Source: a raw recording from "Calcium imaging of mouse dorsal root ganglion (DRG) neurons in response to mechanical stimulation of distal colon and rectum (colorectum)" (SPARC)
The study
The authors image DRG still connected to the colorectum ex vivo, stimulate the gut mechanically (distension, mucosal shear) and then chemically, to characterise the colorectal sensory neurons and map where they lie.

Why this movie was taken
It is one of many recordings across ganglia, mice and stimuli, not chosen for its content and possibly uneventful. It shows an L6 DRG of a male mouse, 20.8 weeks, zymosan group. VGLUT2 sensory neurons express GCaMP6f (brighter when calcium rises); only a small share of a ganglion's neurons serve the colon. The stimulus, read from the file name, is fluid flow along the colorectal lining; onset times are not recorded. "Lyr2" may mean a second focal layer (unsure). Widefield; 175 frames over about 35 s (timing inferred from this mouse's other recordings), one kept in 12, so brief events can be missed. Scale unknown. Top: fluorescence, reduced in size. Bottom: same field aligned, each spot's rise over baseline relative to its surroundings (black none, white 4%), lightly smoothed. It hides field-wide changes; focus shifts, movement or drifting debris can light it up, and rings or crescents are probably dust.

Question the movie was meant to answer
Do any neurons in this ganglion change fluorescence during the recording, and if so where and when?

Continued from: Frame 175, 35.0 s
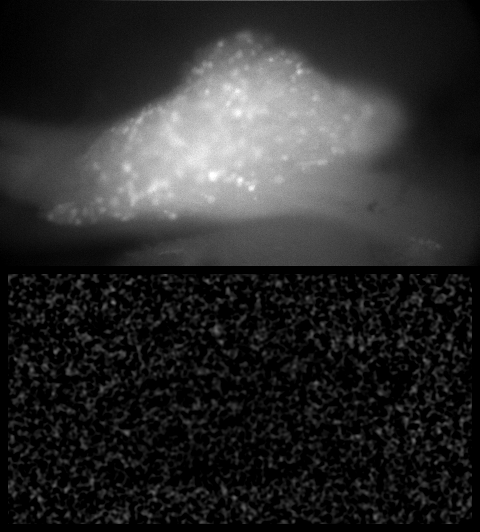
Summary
Sensory neurons in the L6 ganglion can report activity of their distant endings because spikes reaching the soma open calcium channels, and the calcium brightens GCaMP6f. Most of the ganglion stayed at rest. Three neurons on the upper flank, in the half away from the tapered end and about four soma-widths apart, became active in overlapping sequence. The first rose in two steps from 0.4–0.8 s, stayed high from about 2.6 to 5.2 s, and was back at background by about 9 s. The second appeared at 3.6–3.8 s, eased to a moderate plateau, declined slowly from about 11 s and was lost by about 18 s. The third made a weak first rise at about 4.8–5.4 s, then rose abruptly from 6.0 s, stayed near 7% until about 9.7 s, and cleared in stages, leaving only a trace after 15.5 s. Such sustained signals probably reflect repeated spiking, with recovery once extrusion exceeded entry. A dim soma just beneath the third probably fired in six short bouts, near 2.0, 6.4, 10.1, 12.9, 15.1 and 17.7 s, then stopped. A small spot below the peak possibly fired weakly after 24.5 s, but it appeared with a tissue shift. Broad glows near the lower margin were more likely slight tissue or focus movement. The ganglion ended quiet.

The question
Yes: three neurons clearly changed fluorescence, all on the upper flank of the blunt half, during roughly 0.4–18 s. The 5.8 s frame shows the first and second active together. The 12.7 s frame shows the third strong, the second weaker, the first at background and the dim fourth cell beneath the third. The 0.0, 21.7 and 35.0 s frames show none of them active. The fourth cell is probable, because it rises six times at one fixed place out of step with tissue movement. Its more blurred neighbour, raised from about 5.5 to 18 s, is possible. The weak spots below the peak, one at 5–10 s and a separate one after 24.5 s, both begin with tissue shifts and are only possible.

The movie therefore answers clearly for three cells and partly for weaker ones. It cannot show that flow caused the changes. In this mouse's recording labelled as distension at the same focal layer, the first cell's place again shows a strong rise, while those of the second and third stay flat.

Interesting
1. The three responders share one region and activate in sequence. In earlier work most classes of colorectal neuron did not cluster within L6 (PMC6513768), and dye coupling between neurons and neighbours' satellite glia was absent in three-month-old mice and limited at 8–24 months (PMC9916822), so neither grouping nor coupling is an easy explanation, though inflammation may change coupling. Endings recruited along the flow path, or chance, remain. The sequence is clear; its cause is a guess. Test with retrograde tracing from the colon, timed repeats with reversed flow, and a gap-junction blocker.

2. Firing patterns differ: the first cell climbs in steps, the third switches on within about half a second, the second sags over several seconds, and the weak fourth repeats short bouts every two to four seconds. Endings may differ in firing rate or adaptation, or somata in calcium clearance. I am fairly sure of the differences, less of the cause. Test with unclipped traces at full frame rate and single-unit recording.

3. The first cell may belong to a different class from the second and third. Elsewhere, mucosal afferents respond to shear but not distension, and muscular-mucosal ones to both (PMC6513768). The first cell's place is active in the distension recording and in a shear recording at the other layer, which fits a muscular-mucosal afferent or a spontaneously bursting one; the other two would fit mucosal afferents if flow drove them. Confidence is low, with one recording each and a slightly different focus. Test with repeated, time-stamped flow and distension in one focal plane.

